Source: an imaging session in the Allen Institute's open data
# The motor cortex neuron that went quiet when its activity began to earn water

For nearly four minutes, while a mouse sat with nothing to do, one neuron near the top of its motor cortex produced burst after burst. Then a task began in which that neuron's activity earned water, and its activity fell by 90%. It recovered in part over the next 19 minutes, but never regained its resting level. Had it simply kept its resting behaviour, it would have won roughly three trials in four. It won 35% of the first 20, and 59% overall.

Most of the other recorded cells went the other way, and three that had been silent were active within the first seconds. The improvement that followed looks like the usual learning curve for such tasks. Here it started from a low point that arrived with the task itself. The session suggests that what a cortical cell does at rest can be a poor guide to what it will do when the animal needs it.

## The circuit and the task

The cells lay 125 micrometres deep in primary motor cortex, in the upper part of layer 2/3. Excitatory neurons in this layer combine input from sensory cortex, the thalamus and each other. They project to layer 5, which carries motor cortex output to the brainstem and spinal cord.

In this five-month-old male mouse, excitatory neurons made the calcium indicator GCaMP6s, which brightens after spikes and fades over a second or more. A two-photon microscope followed 22 hand-picked cells, in a field 0.8 millimetres across, at 19 frames per second. Activity is given as ΔF/F, the rise in brightness relative to baseline, so a value of 1 means a doubling. A "burst" here is a calcium transient, since individual spikes were not resolved.

One cell, the conditioned neuron, controlled a motorised water spout. After a start tone, the spout stepped toward the mouth whenever this cell's brightness exceeded a threshold, and faster the brighter it became. Nine steps, about 6 millimetres, had to be completed within 10 seconds. A lick then released water. After a reward, the next trial waited until the cell was quiet again. The mouse succeeded on 58 of 99 trials, taking a median of 3.9 seconds. The cell's recorded brightness, passed through the spout's rule, reproduces 98 of the 99 outcomes, so both the identity of the controlling cell and its timing are secure.

Other work on this task found that mice typically improve within tens of trials, and that the conditioned neuron increases its activity more than most surrounding cells (Daie and colleagues, 2026, bioRxiv preprint). All the measurements below come from this one session in one mouse.

## The rewarded cell fell quiet as the task began

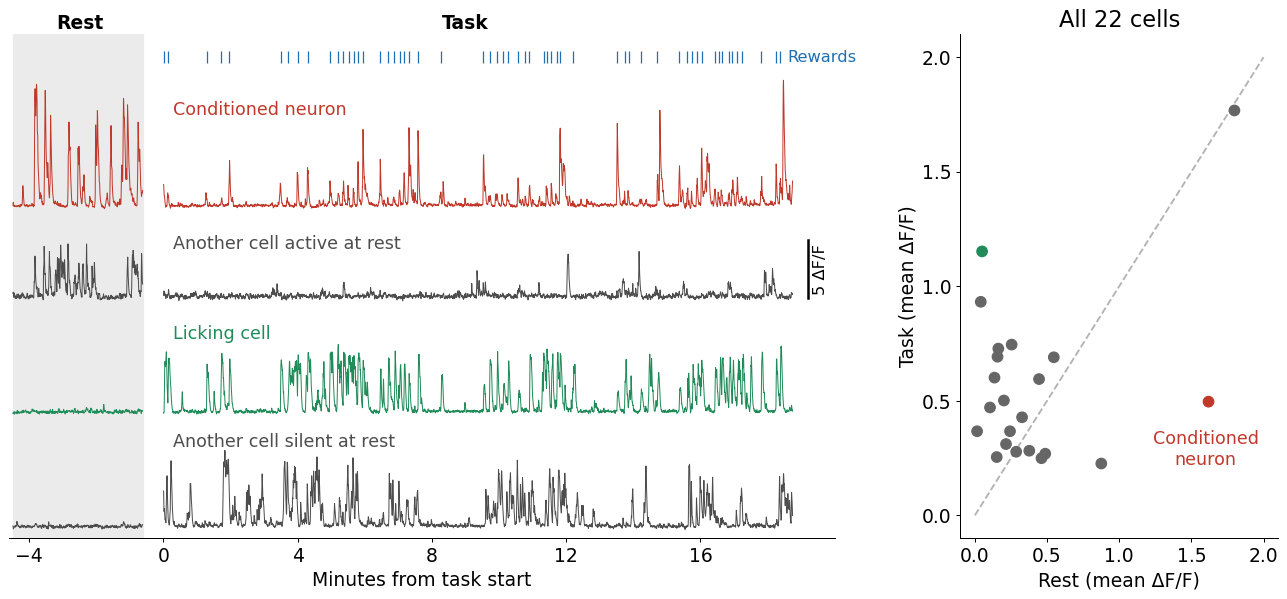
The traces show four cells at rest and during the task. The scatter plot compares the two conditions for all 22, with cells above the dashed line being more active in the task.

The conditioned neuron averaged 1.62 ΔF/F at rest, 0.16 over the first 20 trials and 0.50 over the whole task. Its best task stretch of the same length as the rest period reached 0.81, half the resting value. Its bursts mainly became smaller: the median peak fell from 5.4 to 1.7 ΔF/F. Bursts large enough to drive the spout at full speed came three times a minute at rest and 0.75 times a minute in the task.

Fading or loss of focus does not explain this. The cell's baseline brightness stayed within about 5% of its resting value, and its largest burst of the whole recording, 11 ΔF/F, came in the last minute of the task. Nor does it seem to have been chosen during one lucky spell. It had been selected by 50 seconds into the rest period and averaged 1.69 for the remainder. The choice of cell may still matter. In the published version of the task, experimenters deliberately pick active cells that respond weakly to the start of a trial, so a poor beginning may be partly by design.

The likeliest cause of the fall is a change of brain state as the mouse went from idling to working, although that switch was seen only once. There are precedents. In whisker motor cortex, layer 2/3 neurons hyperpolarise and fire less when whisking begins (Sreenivasan and colleagues, 2016, Neuron). In layer 5 of motor cortex, movement quiets some cells by reducing the fluctuations of their membrane potential, while exciting others through a mechanism that depends on noradrenaline (Schiemann and colleagues, 2015, Cell Reports). A reasonable guess is that the conditioned neuron owed its large resting bursts to slow swings of input that engagement removed. Neither its inputs nor the mouse's arousal were measured.

## A different set of cells took over

The circuit as a whole did not go quiet. Fifteen of the 22 cells were more active in the task. Nine of them exceeded their resting level in every task stretch of equal length. Only two cells showed an equally consistent fall: the conditioned neuron, and another that dropped from 0.88 to 0.23 ΔF/F. Across these hand-picked cells, activity at rest did not predict activity in the task (rank correlation −0.24, not significant).

Three cells never once doubled their brightness at rest. In the task they spent 9%, 29% and 35% of the time above that level. One was already above it when recording resumed for the first trial, and the other two crossed it within two seconds. That is too early for anything learned in this session. They were probably responding to inputs that come with the task, such as those related to licking, posture or expecting water.

Some organisation survived the switch. Pairs of cells that fluctuated together at rest tended to do so in the task as well: the two patterns of pairwise correlation agreed at 0.47, or 0.29 without the signal common to all cells, both higher than in any of 1,000 shuffles of cell identity. This fits a stable set of connections and shared inputs, with the animal's state deciding which cells get to use them.

## The conditioned neuron recovered unevenly

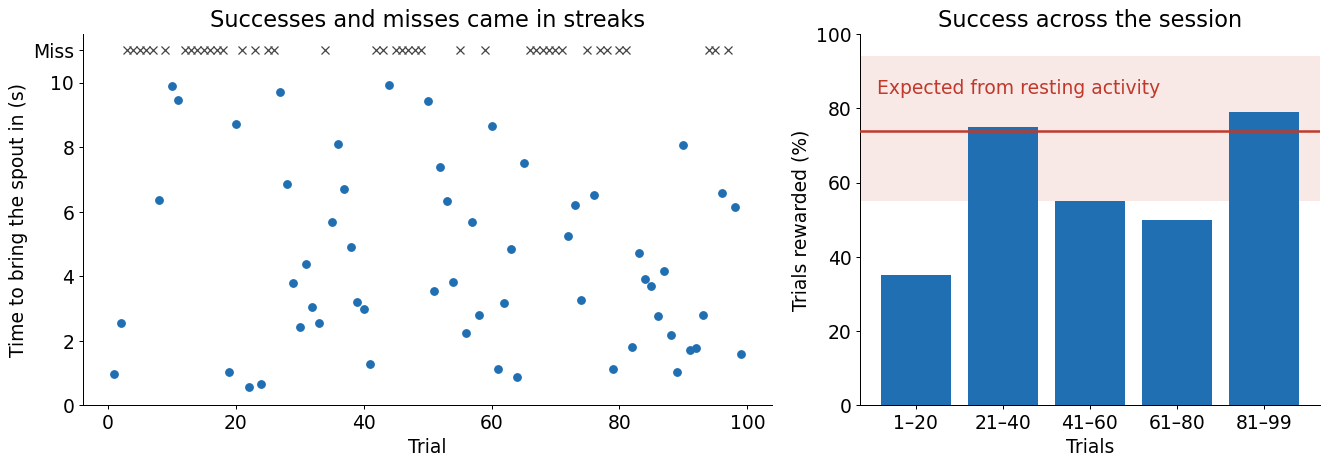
The left panel shows every trial. The right panel compares success with the 74% that the cell's resting activity would have earned under the same rules, including the wait for quiet. Its shaded band, about 55% to 94%, is the uncertainty that comes with so short a rest period.

Success in five consecutive blocks of about 20 trials was 35%, 75%, 55%, 50% and 79%. Only the first block fell far short of the resting expectation, and two later ones matched it, since modest bursts were enough to win. While the spout was under its control, the conditioned neuron averaged 0.10 ΔF/F in the first block and 0.26 afterwards.

The upward trend in actual outcomes was marginal (p = 0.06), but the experimenter made small changes to the threshold, ending with a slightly harder one. With that final threshold throughout and baseline drift removed, the cell would have won 25% of the first block and 79% of the last (trend across trials, p = 0.006, treating trials as independent). With the starting threshold the trend was weaker (p = 0.03 to 0.06). Most of the gain was in place by trial 40, and success showed no reliable trend once the first block was over.

Outcomes came in streaks. A success followed 70% of successes but only 41% of misses, a difference that the poor opening block does not account for (p = 0.006). In the two seconds before a trial, the population revealed the previous outcome with 90% accuracy on held-out trials, as expected so soon after drinking. It did not predict the coming outcome better than chance. Whatever sustained the streaks was not evident in these cells between trials.

The conditioned neuron also had no reliable immediate response to the start of a trial. Five other cells did rise at that moment, but reliably only after a success, when the spout withdrew over its full distance. Their response probably reflects the withdrawal or the end of drinking more than the tone.

Reinforcement may have taught the mouse to enter a state that favours the conditioned neuron. Alternatively, the initial suppression may simply have worn off, with motivation rising and falling along the way. Because the cell was returning toward a level it had already shown, this session cannot separate the two.

## A group of four cells rose before the conditioned neuron

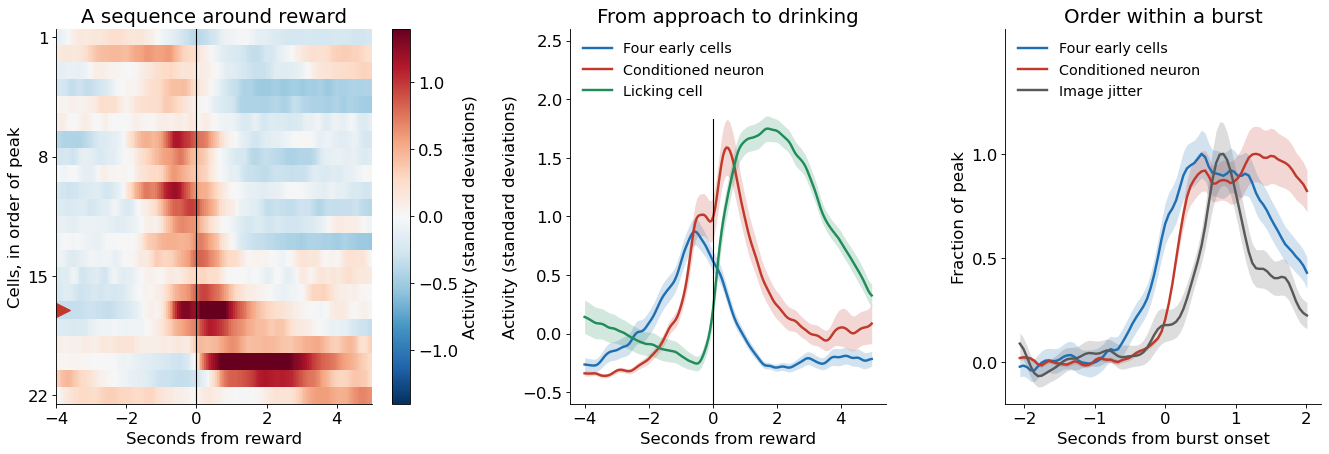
The left panel orders cells by their peak time on half of the rewarded trials and displays the other half, with an arrowhead at the conditioned neuron. The middle panel follows selected cells through the reward. The right panel aligns activity to the start of the conditioned neuron's bursts. Shading is standard error.

The four most closely correlated cells formed a loose group, with an average correlation of 0.40 among themselves against 0.06 for all pairs. The group was already there at rest, at 0.31. These early cells rose around 54 of the conditioned neuron's 60 clear burst onsets, and reached half their peak about 0.26 seconds before it did (95% interval 0.15 to 0.36). Their rise therefore preceded the rapid spout movement that its bursts caused during trials. They were not alone: at least three other cells led by as much or more.

The link was far from obligatory. The group had 105 episodes of activity, and the conditioned neuron joined 53% of them, where chance would give 33%. The group did not fire more often as performance improved: it had 6.3 episodes a minute in the first 20 trials and 5.4 afterwards. What changed was the conditioned neuron's participation, from 25% to 62%. However, its activity at arbitrary moments rose in proportion, from 14% to 38%. It became more active in general, with no sign of a specifically stronger tie to these four cells.

A quarter of a second is far too long for a single synapse. The group and the conditioned neuron more probably share a building input, which the conditioned neuron follows later and less reliably. One guess is that this input belongs to a body movement, although the only sign of movement came later. Frame-to-frame jitter across the other cells, an indirect sign of brain motion, rose just before reward, by about 12% beyond the extra noise expected from brighter cells.

The bursts themselves are unlikely to be motion artefacts. Jitter peaked about 0.8 seconds after they began, and measured brain displacement accounted for only 4% of the conditioned neuron's variance. Background glow is also insufficient, since the cell brightened about eight times as much as the median cell at those moments.

## Drinking switched one set of cells off and another on

Twenty of the 22 cells changed their activity around reward more than time-shifted controls did. Eleven peaked before the rewarded lick, mostly in the final second. Five, including the conditioned neuron, peaked in the half second after it. Three peaked one to two seconds into drinking, and one at about five seconds. Between random halves of the trials, typically 16 of the 20 kept their peak time to within half a second. Four cells with no single clear peak moved about, leaving the overall order moderately repeatable (rank correlation about 0.6). Each cell's time course was similar in the first and second halves of the session (median correlation 0.93).

Once the mouse was drinking, at about seven licks a second, seven cells fell significantly below their usual level. The cells of the approach gave way to a few cells of consumption. The most dependable of these, the licking cell in the figures, more than doubled its brightness after 56 of 58 rewards. It reached half its peak 0.2 seconds after the rewarded lick, and a second drinking cell followed at 0.6 seconds.

The licking cell did not need water. On five missed trials the spout came close enough for the tongue to touch it without reward, and the cell rose on all five. It thus appears to follow the movement or touch of the tongue. The accompanying decline in other cells could come from local inhibition recruited by licking, or just from the end of the drive that had sustained them.

## Most of the conditioned neuron's signal came too late to count

The conditioned neuron's signal outlasted its job. On 34 of 58 successes it reached peak brightness after the spout had arrived. Of all its above-threshold signal, 82% fell outside the periods when it could move the spout, although those intervals took up only 40% of the session. Waiting for the cell to quiet down added 116 seconds, about a tenth of the session, and once held up the next trial for 15 seconds.

An overshoot of this size is built in, because a strong burst ends the trial quickly and the indicator fades slowly. The cell's resting activity, run through the same rules, would have put 95% of its signal outside those periods, or 85% if shrunk to its average level in the task. Indeed, the large resting bursts would have caused such long waits that they would have earned water no faster than the mouse actually did, about three rewards a minute.

One feature did not appear in the resting activity. On 42 of the 58 successes the cell brightened again in the half second after the rewarded lick, on average from 1.5 to 2.2 ΔF/F. This is the second hump in the middle panel above. The cell may receive fresh excitation from the spout's arrival or the start of drinking, although brain motion at that moment could exaggerate the dip between the humps.

## Some cells cared how the approach unfolded

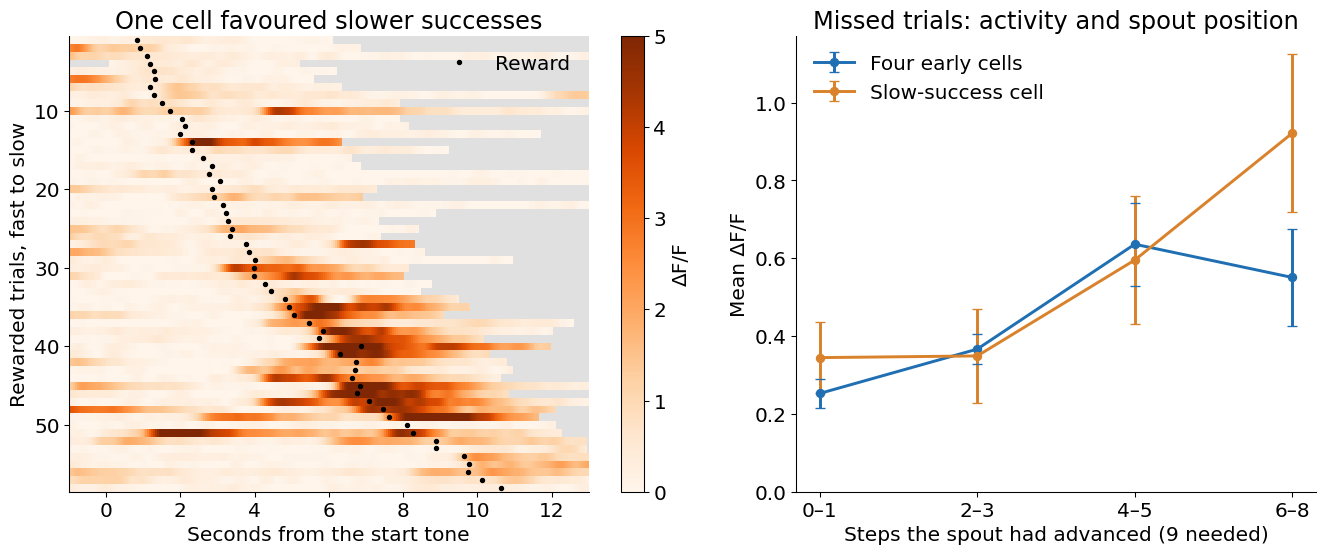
The left panel shows one cell on every rewarded trial, with grey marking times outside that trial. The right panel shows activity on missed trials according to how far the spout had come.

This cell, singled out after inspecting all 22, responded very differently to the same reward depending on what led up to it. Around reward it averaged 0.8 ΔF/F on the 36 successes that took under five seconds, and 3.1 on the 13 that took five to eight seconds, a contrast present in both halves of the session. It was not a simple clock. On the nine slowest successes it averaged only 1.1, and on misses it did not rise reliably with time. Its overall relation to trial length (rank correlation 0.41, p = 0.001) weakened to 0.23, no longer significant, after allowing for the conditioned neuron's activity, trial number and time since the last reward.

Misses offer another view, because the spout crept forward even then, by a median of five of the nine steps. Most of those steps, 84%, came from momentary flickers while the conditioned neuron's half-second average was below threshold. Much of the feedback on a miss therefore reflected measurement noise or very weak activity.

At equal times into a missed trial, the slow-success cell was more active when the spout was nearer (correlation 0.27, p = 0.004), though this depended on the five misses with licking. The four early cells rose from 0.25 ΔF/F with the spout far away to 0.64 with it halfway in, and no further as it came closer. For each of them the relation to position was modest, with correlations of 0.15 to 0.24 over all misses and 0.25 to 0.30 on those without licking.

One guess is that these cells reflect preparation to lick, which a slow approach gives time to develop, or whisker contact. In the published version of the task, a pole on the spout lets the whiskers sense its approach. The influence may also run the other way, since the early cells began to rise even before these small steps. In a loop where the circuit moves the spout and the spout stimulates the animal, cause and effect are hard to pull apart.

## What the session adds

In this patch of motor cortex, the difference between resting and working was larger, for the conditioned neuron's activity, than anything gained during the task. The other cells ran through a repeatable pattern of approach and drinking around each success. A learning curve that begins at the first trial would show a cell more than tripling its activity. With the preceding rest included, it shows a cell recovering less than half of what it had lost, though at times enough to win as often as its resting activity would have. Whether that is common, and whether reward drove the recovery, would take more conditioned cells, a second rest period and a comparison with rewards given regardless of activity.

